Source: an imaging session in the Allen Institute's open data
# Interneurons that prefer an empty screen: how images and running divide inhibitory cells in mouse visual cortex

A picture flashed on a screen might be expected to recruit the inhibitory neurons of visual cortex. In this patch of one mouse's cortex, most of them seemed instead to be held down by pictures. During one brief spell of blank screen, the population was more active than in any comparable stretch of quiet viewing. One of eight photographs acted as a partial blank: for as long as it kept flashing, two thirds of the interneurons held a raised level while a small group fell quiet.

A slower influence acted on the same cells. A few seconds of running left many deep interneurons raised and many superficial ones depressed for most of a minute. The activity of these cells at any moment therefore depended both on which image was being shown and on what the mouse had recently done.

## The circuit and the experiment

Cortical interneurons come in several families. From other work, parvalbumin cells inhibit the cell bodies of excitatory neurons, and somatostatin cells inhibit their dendrites. VIP cells and somatostatin cells inhibit each other. Layer 1, just under the surface, has its own interneurons, which act on the topmost dendrites. More interneuron activity need not mean more inhibition of excitatory cells, because much of it is aimed at other interneurons.

Here the calcium indicator jGCaMP8s was targeted to all inhibitory families in an eight-month-old male mouse. Eight planes of primary visual cortex, each 400 µm wide and lying 32 to 305 µm deep, were imaged 9.5 times a second for an hour. They yielded 733 cell bodies, with no sign of a cell appearing in two planes. The families were not told apart, so every assignment to a family below is a guess. Activity is given as ΔF/F, the fractional rise in fluorescence over a cell's baseline. A fixed background makes this measure understate changes in the dim upper planes.

The mouse was at the training stage that introduces natural images. One image flashed for 250 ms every 750 ms, typically for about ten seconds, and was then replaced by another. Licking after a change earned water. For 36 minutes the mouse caught 68% of changes, while licking at 13% of comparable repeats. Then it quit and ignored all of the next 127, although it still licked at free water. It ran for only 5% of the hour.

## One image raises two thirds of the cells

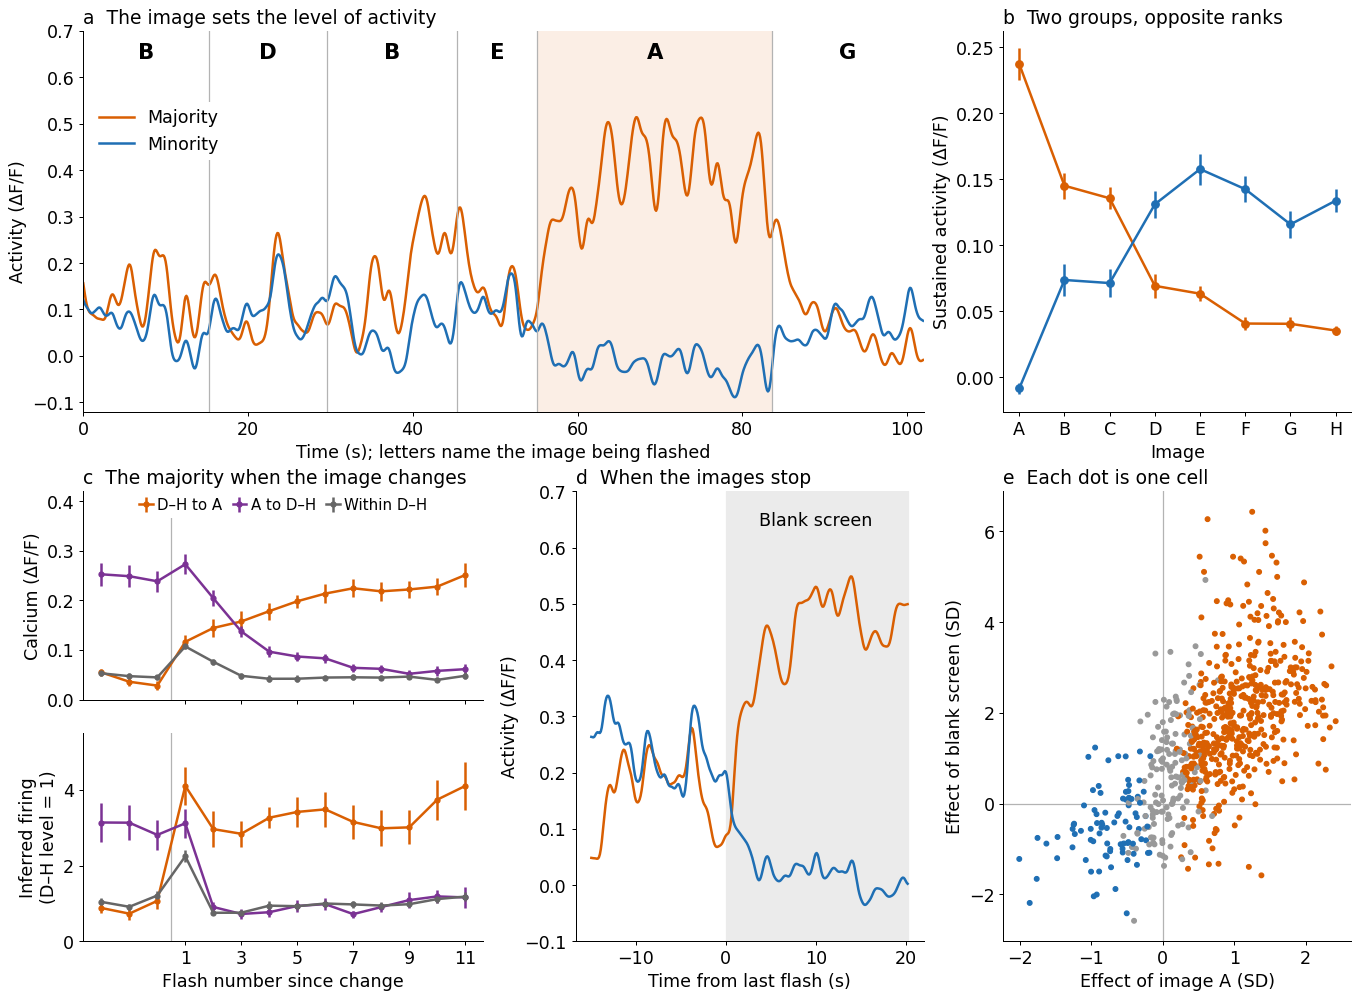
The images are lettered A to H here by the activity they sustained (A is number 62 in the Allen Institute's set). With the mouse at rest and the first five flashes past, the population averaged 0.18 ΔF/F under image A and 0.06 under images E to H. Image identity affected 94% of cells, but their preferences were far from evenly spread. Of the 733 cells, 406 were most active under A, where an even share would be 92.

The cells formed a continuum with two opposed ends. A majority of 493 cells (67%) were reliably more active under A than under E to H, and a minority of 90 (12%) were reliably less active. Panel a shows a strong example. Images B and C, which played no part in defining the groups, put both at intermediate levels (panel b). The majority made up 74% of cells between 71 and 228 µm, but only 42% in the topmost plane. The minority was scarcest at 71 and 111 µm (5%) and made up 17% of the two deepest planes.

What differed between images was a standing level. Late in the grey gap between flashes, the population still stood at 0.17 under A against 0.06 under E to H. This was not a pile-up of larger flash responses: in the majority, images A and G evoked similar ripples, about 0.02, on levels that differed sixfold.

The calcium signal took seconds to follow a change of image (panel c). When A replaced one of images D to H, the majority climbed from 0.04 to 0.12 on the first flash and 0.25 by the eleventh. After the reverse switch it took about six flashes to subside. Much of this lag is probably calcium accumulating and clearing. Firing inferred from the traces had already tripled by the second flash of A, and was back down by the second flash of the next image.

The difference between images remained threefold when the wheel was motionless and the mouse was not licking. It persisted, somewhat smaller, after the mouse quit. Nor was it merely glow from the neuropil, the mesh of labelled fibres around each cell. With that glow fully subtracted, 424 cells still rose under A and 98 fell.

## A blank screen does the same

When the flashes ended, imaging continued for 20 seconds with the mouse sitting still. Within seconds the majority surged and the minority subsided (panel d): 89% of the former rose and 81% of the latter fell. The population averaged 0.37 over the last 16 seconds, above every equally long resting stretch of the task.

Cell by cell, the effect of image A predicted the effect of the blank, with a rank correlation of 0.70 (panel e). None of 100 resting stretches under images D to H exceeded 0.46. This evidence rests on one short episode, which began 41 seconds after a run. The blank before the task, when the mouse was running, agreed more weakly, at 0.47, and the population then averaged only 0.17, no more than under image A.

The simplest reading is that most images suppress the majority, and image A largely fails to. In keeping with this, each flash of A drove the minority by only 0.02, against 0.05 to 0.08 for the other images. Image A may offer little contrast in the part of the visual field that this patch serves. That is a guess, since the pictures themselves were not available. It was not invisible: the majority still responded to each flash, and the working mouse caught 10 of 15 changes to it.

Other work supplies a possible circuit. VIP cells favour weak contrast and are suppressed by strong contrast, while somatostatin cells do the opposite (Millman and colleagues, 2020). Familiar images suppress VIP cells in this same task (Garrett and colleagues, 2020), although how well this mouse knew its images is unknown. In auditory cortex, somatostatin cells also restrain layer 1 interneurons (Abs and colleagues, 2018). The minority could thus be somatostatin cells that hold the others down whenever an image drives them well. But two thirds of all interneurons is too many for VIP cells alone, so the release probably spans several families.

## The minority responds first

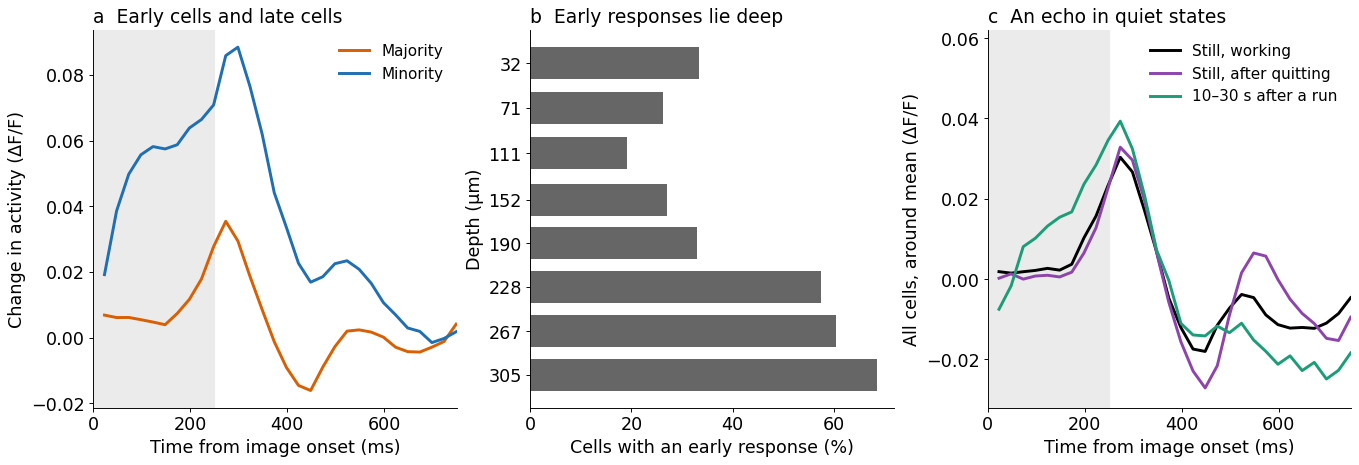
Within each flash (shaded), the groups took turns. Among cells with a measurable response, the median minority cell reached half its peak about 100 ms after the image appeared, and the median majority cell at about 220 ms. The same gap held among deep cells alone. Absolute times are uncertain by a few tens of milliseconds, and single cells kept their rank only moderately well between the two halves of the session (correlation 0.36).

An early rise, within about 150 ms, occurred in 73% of the minority and 36% of the majority. It also depended on depth, being found in 62% of cells at 228 µm or deeper and in 27% of those above. Early and late cells then converged, with 70% of all cells peaking between 220 and 320 ms, around the time the image vanished.

Deeper cells lie nearer to layer 4, where input from the thalamus arrives, and probably receive more direct drive. Such prompt responses would also fit parvalbumin cells. The order suits the idea that early cells restrain late ones. Under image A, which barely drove the minority, the majority's average response came forward to about 100 ms. However, images B and H drove the minority about equally at first (0.05), yet the majority rose early under B (0.02) and dipped slightly under H. The minority therefore cannot be the only thing setting its timing.

## An echo grows as the mouse settles

After its peak at about 270 ms, population activity dipped at 450 ms and rose again at 520 to 550 ms, while the screen was grey (panel c above). The spacing of the peaks corresponds to roughly four cycles per second.

This echo depended on the animal's state. Measured as the rise between these two fixed times, it was 0.002 ΔF/F in the first 20 minutes, 0.012 in the next ten and 0.026 in the last 20. It thus began to grow before the mouse quit. Slow deterioration of the recording does not explain it, because a run erased it even late in the session. After quitting, the echo was 0.029 during long rests, but 0.002 between 10 and 30 seconds after a run. It was also nearly absent under image A (0.002) and largest under H (0.030).

The echo was only about 1.2 times larger in cell bodies than in the surrounding fibres, so it is best regarded as a property of the whole inhibitory network. Familiar stimuli are known to evoke oscillations near 5 Hz in mouse visual cortex (Gao and colleagues, 2021), and the echo may be one cycle of such a rhythm, emerging as arousal falls. It could instead be a delayed response to the image's disappearance. A single flash duration cannot separate the two.

## Running unites the cells, and its aftermath divides them

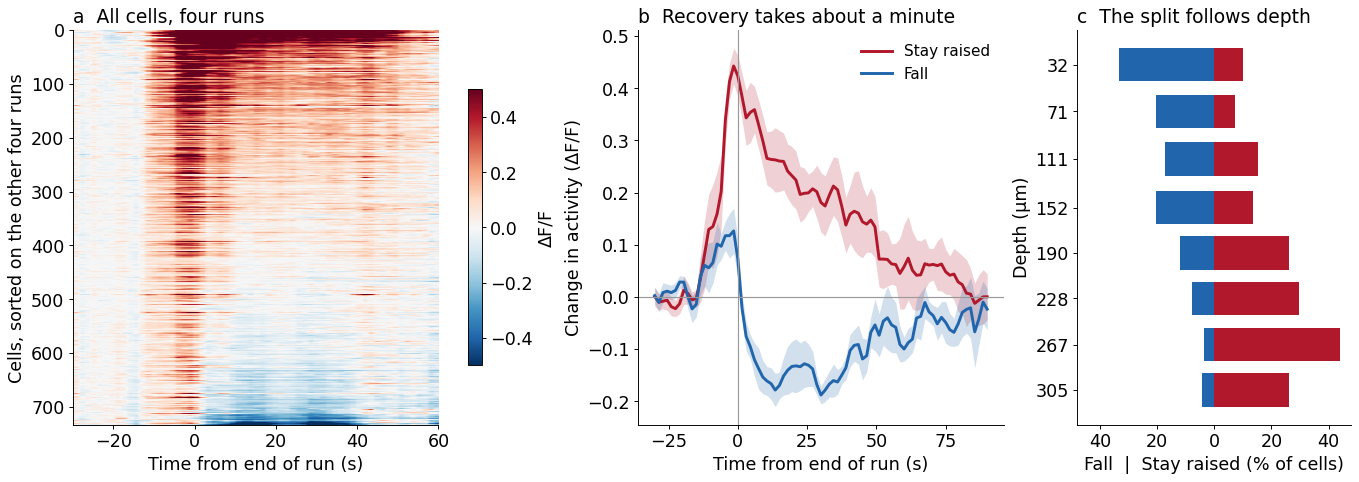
Because this mouse seldom ran, eight runs stood well apart from the others, each lasting 3 to 13 seconds at 3 to 7 cm/s. Allowing for the image on the screen, they excited 620 cells (85%) and suppressed three. The average rise was 0.33 ΔF/F, nearly three times the population effect of image A, and the middle 80% of cells ranged from 0.05 to 0.67. The majority gained about twice as much as the minority, 0.37 against 0.19. Broad recruitment of interneurons by running is well known (Pakan and colleagues, 2016).

The surprise came after the mouse stopped. Between 10 and 30 seconds later, 168 cells remained reliably above their earlier level and 100 had dropped below it. Of those 100, 58 had been reliably excited by the run itself. Judged on runs not used to pick them, the raised cells stood about 0.2 above baseline and the depressed cells about 0.15 below. Both took about a minute to recover. The minority's flash response also stayed enlarged: 0.05 at rest, 0.08 during running and 0.09 afterwards.

The split followed depth. In the two top planes, roughly layer 1, 26% of cells fell and 8% stayed raised. In the three deepest, 5% fell and 34% stayed raised. This gradient appeared after seven of the eight runs. Each cell's after-effect was repeatable, correlating at 0.81 between the first three runs and the last five. It was almost unrelated to the cell's response to image A (−0.08), so vision and the aftermath of running divide the population along different lines.

The aftermath probably reflects lingering arousal. The mouse fidgeted more after runs, and nearly the same pattern of cells formed the largest slow fluctuation even a minute or more from any run (correlation 0.85). General dimming of the tissue is not the cause, since the neuropil around the depressed cells stayed level. A small lasting shift in focus is harder to exclude, although it would not explain the simultaneous loss of the echo.

Interneuron subtypes differ in their acetylcholine receptors and in how they follow brain state (Bugeon and colleagues, 2022). In that study, subtypes with more axon in layer 1 favoured arousal, which makes the superficial depression here unexpected. One guess is that deep somatostatin cells stay excited after a run and inhibit layer 1 once its own brief drive has ended.

## Changes register whether or not the mouse cares

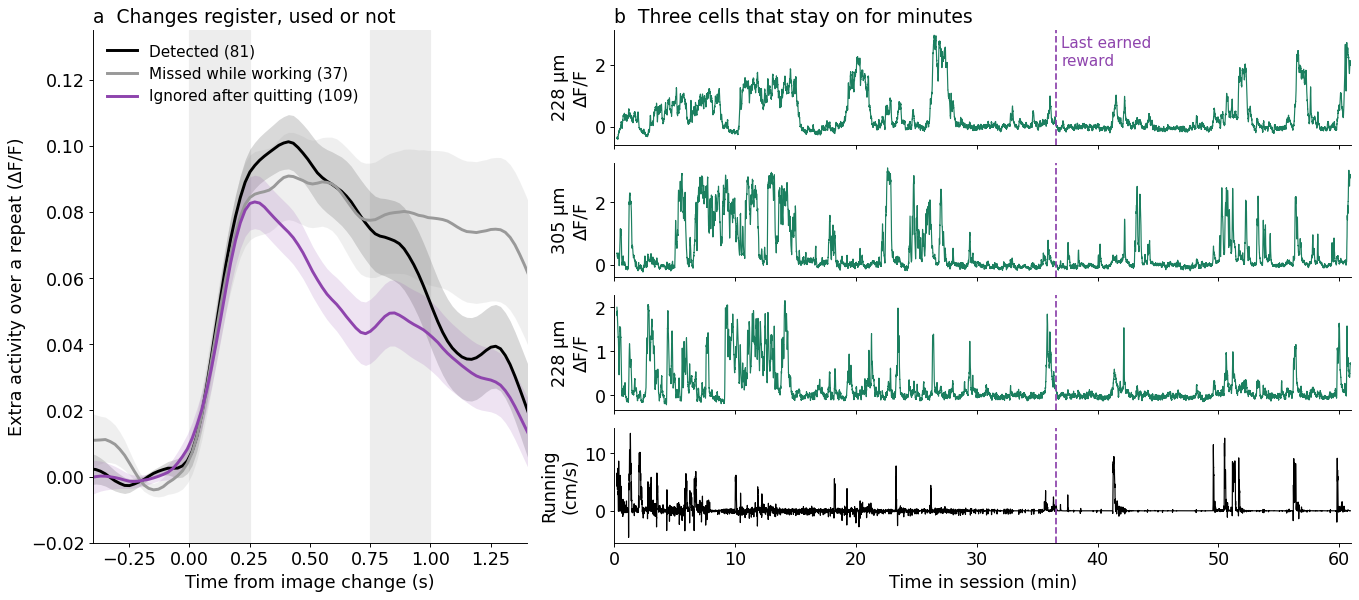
A change of image briefly overrode the opposition between the groups. Within 350 ms, 603 cells (82%) responded more than they had to a repeat of the old image, and one responded less. With neuropil fully subtracted, 430 still showed the excess. It was the same size in majority and minority, about 0.08 ΔF/F. It appeared in 77 to 91% of cells in every plane and, allowing for the fixed background, was about as strong in the top plane as in the deepest. It reached half its height at 110 to 150 ms at every depth. The mouse's first lick typically came at 430 ms.

This early signal hardly depended on the outcome, although it faded sooner after the mouse quit (panel a). In the resting mouse it averaged 0.08 for detected changes, 0.07 for changes missed while working and 0.07 for those ignored after quitting, each with a standard error of about 0.01. Over the following two seconds, only a handful of cells reliably distinguished rewarded changes from those missed while working. The cells were not indifferent to action, since unprompted licks came with a population rise of 0.06. But licking cannot explain a response that survived when the licking stopped.

The probable source is fresh excitatory input that has not adapted to the preceding image. When the mouse gave up, these interneurons went on registering changes, which suggests that the failure lay in motivation or in later stages of processing.

## A few cells stay on for minutes

The median cell's longest spell above 0.5 ΔF/F was 11 seconds, but 22 cells exceeded two minutes. Nineteen of them closely followed the slow pattern that running sets off, so their long spells probably reflect long-lasting states of arousal or calm. Fourteen, all at 190 µm or deeper, rose with the cells that stay raised after a run. Five, at 71 to 152 µm, did the opposite and stayed on through quiet periods, one for 7.2 minutes.

The other three, all deep, followed that pattern loosely at best and switched between near silence and high activity (panel b). Their longest spells lasted 2.4, 4.1 and 4.9 minutes, spanning many image changes, with no matching plateau in the surrounding fibres. They were on for 46 to 61% of the first quarter of an hour and for 6 to 19% of the rest. All switched off near minute 15, long before the mouse quit, though each came on again later. In the top cell of the figure, five long spells each began within about ten seconds of a brief movement, yet other runs produced only small responses.

Some interneurons can fire persistently after sustained excitation (Suzuki and colleagues, 2014), and these three may have a similar switch. Their partly shared timing points equally to a common slow input, perhaps a neuromodulator. Calcium alone cannot show that they spiked throughout.

## What this adds up to

In this one mouse, a change of image or a burst of running recruited most interneurons together. Their differences showed in what followed. For as long as it kept flashing, each image set the balance between a small, early-responding group and a large group that seemed most active with nothing to see. For about a minute, a run shifted a separate balance between deep and superficial cells, probably through arousal. If the guesses about families are right, both balances decide which interneurons control the dendrites of excitatory cells. Identifying these same cells by their genes, and varying local contrast directly, would test that.

